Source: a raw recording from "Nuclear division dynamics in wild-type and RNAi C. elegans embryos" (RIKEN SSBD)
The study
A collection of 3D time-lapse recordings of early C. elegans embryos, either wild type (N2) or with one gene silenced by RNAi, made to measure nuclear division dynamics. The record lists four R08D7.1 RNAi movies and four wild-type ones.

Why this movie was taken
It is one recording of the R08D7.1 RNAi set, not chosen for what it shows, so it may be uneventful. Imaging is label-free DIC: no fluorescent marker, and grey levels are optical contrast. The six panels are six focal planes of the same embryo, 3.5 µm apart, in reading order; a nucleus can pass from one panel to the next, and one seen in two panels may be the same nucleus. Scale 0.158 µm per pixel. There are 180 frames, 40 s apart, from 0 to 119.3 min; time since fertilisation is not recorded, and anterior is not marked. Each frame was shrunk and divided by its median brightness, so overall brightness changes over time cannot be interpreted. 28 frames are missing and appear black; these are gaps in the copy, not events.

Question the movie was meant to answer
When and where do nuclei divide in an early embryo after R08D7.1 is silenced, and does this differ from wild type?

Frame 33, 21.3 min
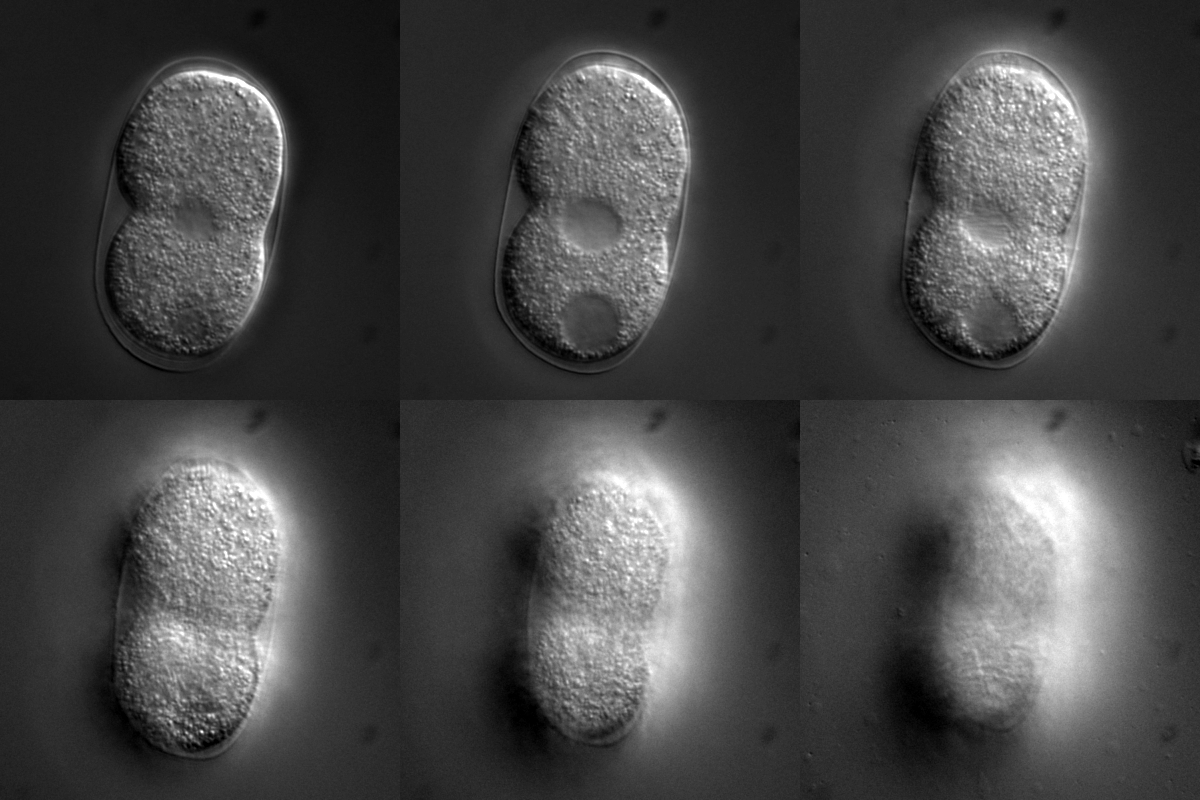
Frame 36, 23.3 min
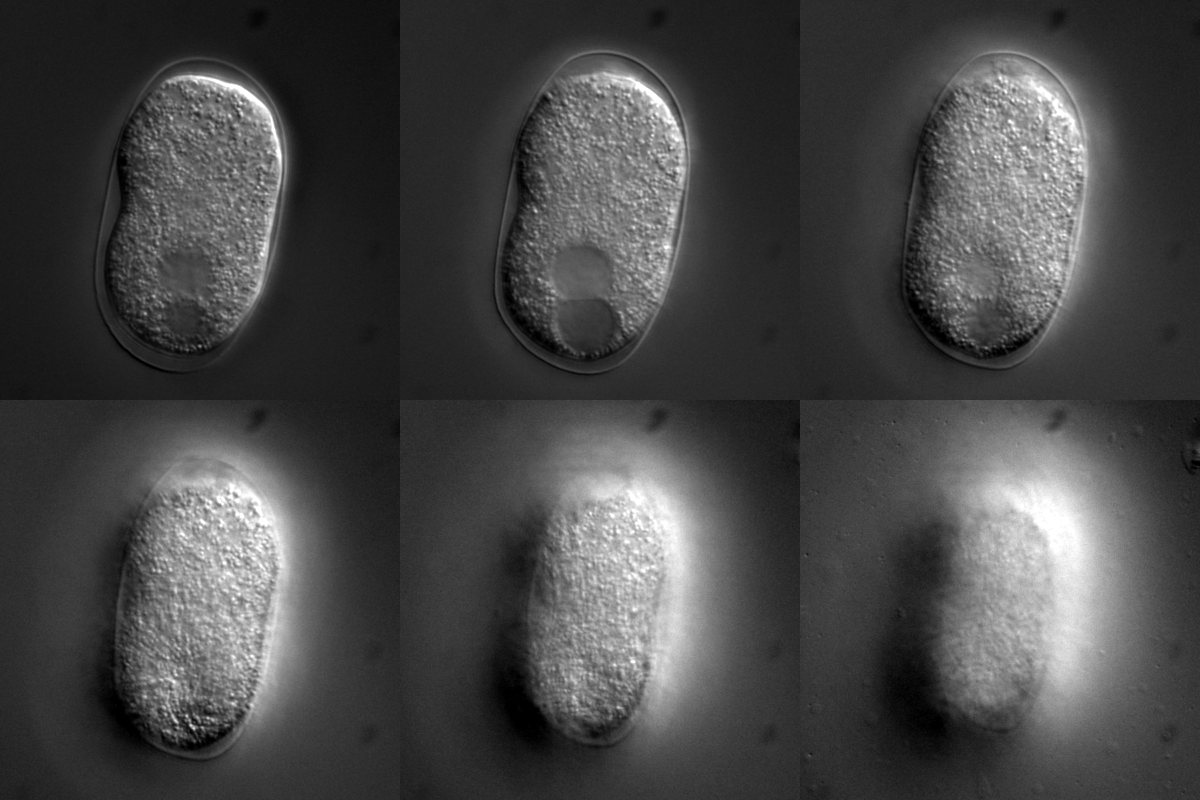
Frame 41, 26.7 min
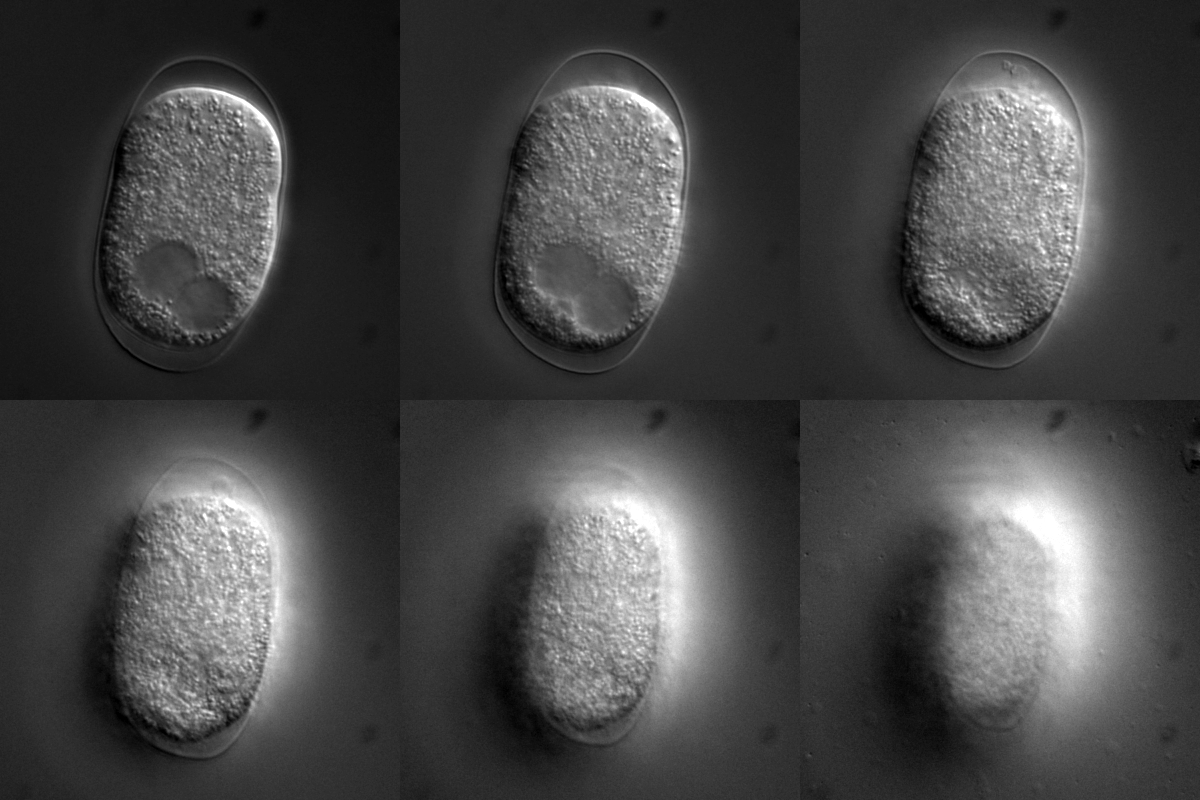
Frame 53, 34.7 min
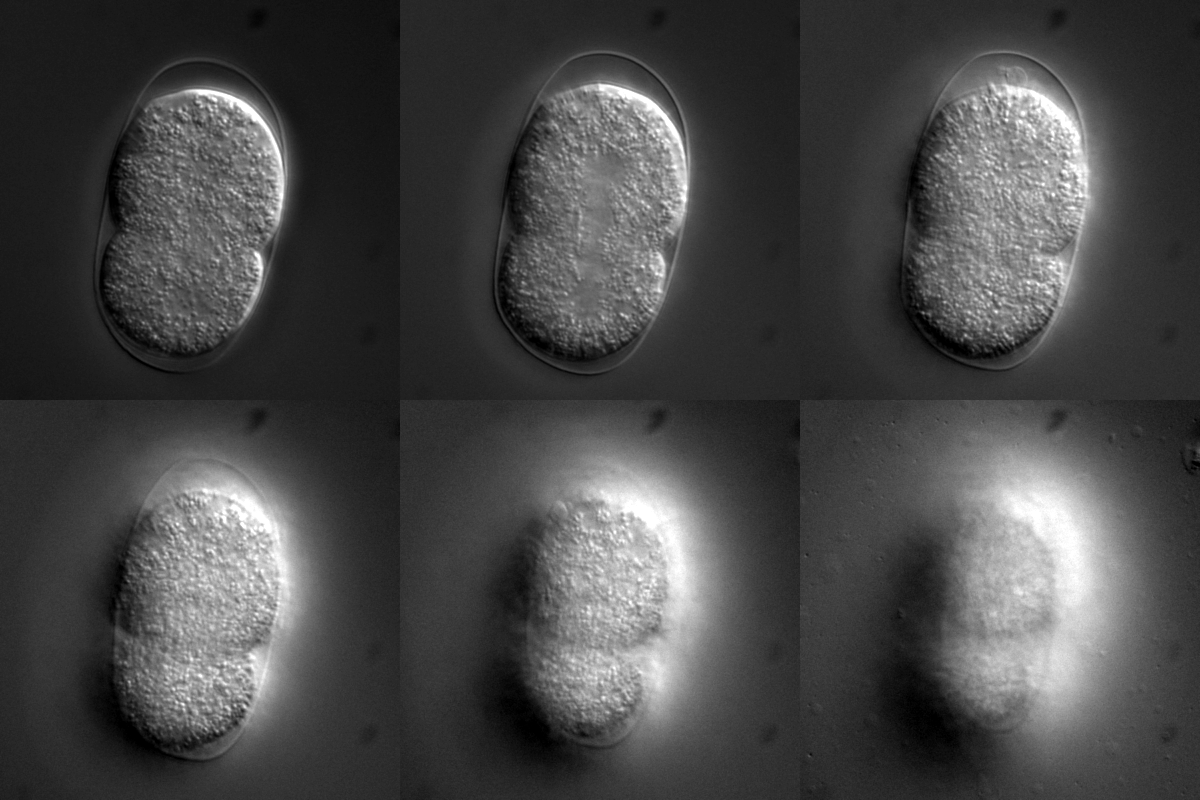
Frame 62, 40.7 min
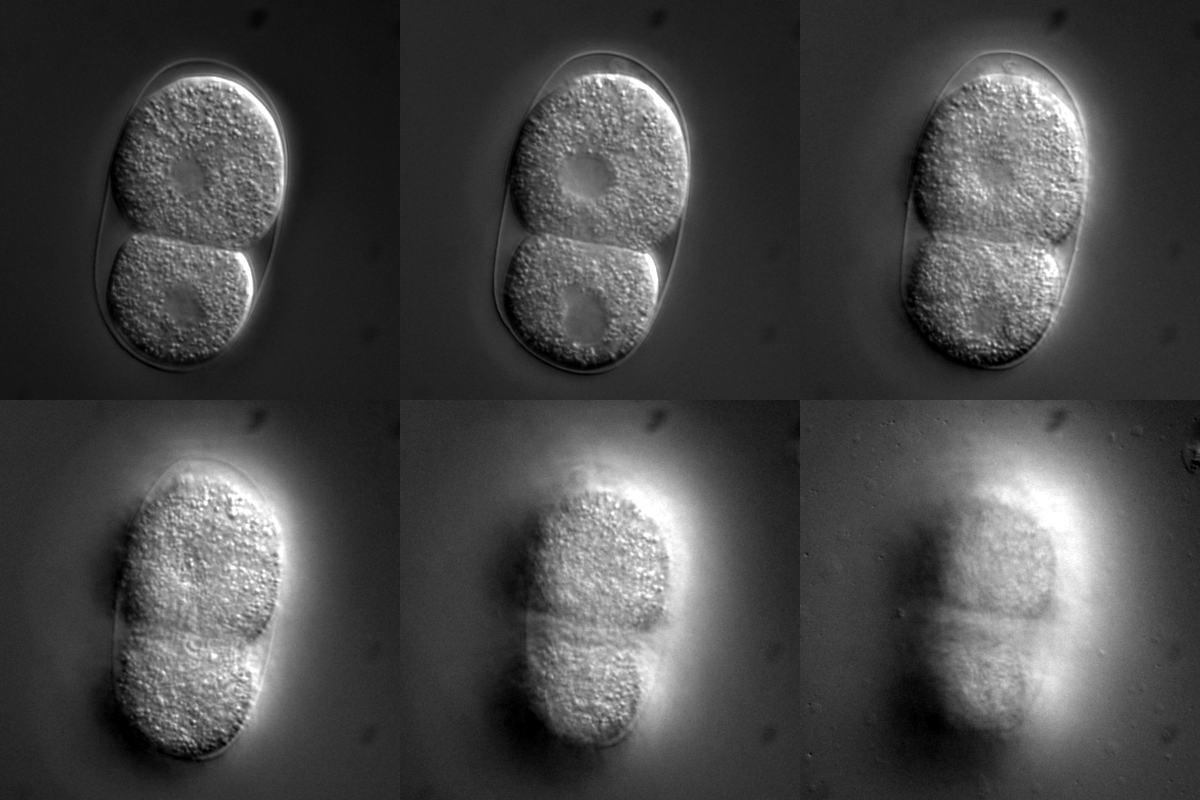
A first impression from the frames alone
Spindle region moves anteriorly after breakdown, opposite to the usual mitotic shift. The yolk-free region moves from about 80% of cell length at 31.3 min to near two-thirds at 32.0 min and nearer the middle by 33.3 min, yet the furrow still lands near 60% and AB is larger than P1. Wild-type spindles usually start central and are pulled posteriorly. Here a similar end position seems to be reached from the other side, so division asymmetry may be set by a force balance that tolerates the starting point, not by a fixed posterior step (inference).

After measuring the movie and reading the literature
Late spindle centering in one worm embryo
In one of five worm embryos compared, the joined egg and sperm nuclei stayed at the rear instead of moving to the middle, and the clear zone where the division apparatus forms then moved and lengthened forward within about three minutes, so the cell still divided only a little further back than the others.

What could not be tested comes first. Spindle poles and chromosomes are not marked or resolved, so I measured a yolk-free area, not a tracked spindle. AB:P1 volume was not measured. The event is in 1 of 5 usable embryos, and 3 of 4 R08D7.1 RNAi embryos centred normally, which speaks against a consistent effect of the gene.

In a normal zygote the pronuclei meet in the posterior half, travel to the middle and break down there; the spindle then shifts backward. Here they met at about 0.76 of cell length, stayed rear for 12-14 frames, and lost their outlines at 0.80-0.81. The clear area then lay at 0.65 in frame 49, 0.59 in frame 50 and about 0.51-0.57 in frames 51-53, when two asters and a midzone are visible. The reader's observation is confirmed. From 47 to 49 both edges go forward; later the anterior edge goes 9 um further while the posterior edge goes 2.7 um back. This looks like translation, then mostly forward elongation, but the area changes from nuclear remnant to spindle, so the split is uncertain. A faint granule-poor zone ahead of the nuclei before breakdown also leaves room for an aster already further forward. Cell drift is excluded. The two-plane minimum could blur the centre, especially at frame 50, but not create a quarter-length shift.

The same kind of measurement (planes 2-3 in the other movies) finds the clear area at 0.45-0.49 at breakdown and then a posterior shift to a peak of 0.54-0.60 in 4 of 4 others; later centroids fall in two of them because the daughters are detected unevenly. Lack of time does not explain the failure, since meeting to breakdown was longer here.

The best explanation is failed prophase centration followed by late centring (about 70%; mechanism untested). The furrow at 0.60, against 0.53-0.56 in the others and 56.7% in print, counts against the claim that the end position fully tolerates the start. One embryo cannot show that a force balance rather than a fixed posterior step sets the asymmetry.

The nearest paper opened, PMC5552355, has slow centration and spindles built in the posterior half that still end correctly. PMC5794175 shows across species that displacement depends on starting position. Centration failure is a standard defect class. What is left is a more extreme start and a forward direction in 1 embryo: a new case of a known kind.

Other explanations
1) Change of identity: the clear area is nuclear remnant first and spindle later, so part of the apparent 47-49 'translation' could be the rear remnant filling with granules while a spindle or aster becomes visible further forward. For: a mildly granule-poor central zone, below my threshold, is already visible ahead of the nuclei in frames 43-47, and chromosomes are unseen. Against: one connected area at 47 and 49, with positions in sequence. Together with one-sided elongation, about 20%.
2) Yolk flow or one aster only: against, two asters and a midzone by 51-54; about 7%.
3) Focus, tilt or projection: the area splits between planes at frame 50, so that centre is less certain; cannot give a quarter-length axial shift; under 5%.
4) Whole-cell drift: tips move only a few px over frames 44-50; excluded.
5) Sporadic failure or handling damage rather than RNAi: not excluded and more likely than a gene effect.
6) The reader's force-balance rule (end position tolerates the start): furrow 0.60 against 0.53-0.56 counts against full tolerance; n=1 cannot test it.

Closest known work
Nearest: PMC5552355 (passages opened; dynactin p150 CAP-Gly mutants): same - normal meeting in the posterior half, slowed centration, defective rotation, spindle assembled in the posterior half, orientation recovering in prometaphase. Different - there the spindle 'had to be moved only slightly to the posterior'; here the clear area starts at about 0.8 and goes anteriorly.
PMC5794175 (passages opened; nematode species): same - some species have nuclei off-centre posteriorly at mitosis onset, spindles end posterior in all, displacement correlates with starting position (R=-0.93). Different - between species; no clear anterior reversal in the passages read.
PMC5071606 (opened; only the abstract passage returned): restoring forces on the displaced metaphase spindle. Different - precision study.
PMC3046959 (passages opened): centration and rotation defects in several mutants; a known class.
PMC13712525 (passages opened): C. inopinata meet at 80% but overcentre before mitosis; C. elegans furrow 56.7 +/- 1.4%.
Left as new: only the extreme posterior start and the forward direction, in 1 embryo.

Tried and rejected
Cell length from automatic masks was discarded because they include the eggshell gap. Metaphase plate not resolvable. Frame 48 mean contaminated by a stray blob. Later control centroids (other3 frames 22-25, other4 13-15) fall to about 0.42-0.49 because the two daughter areas are detected unevenly, so the control end value is a peak shortly after breakdown, not a final position. Wild-type 030304_01 unusable. Searches for R08D7.1 and bud-13 (gene identity from memory, unchecked) gave nothing specific. Not run: pole tracking, AB:P1 volume, the two unopened wild types.

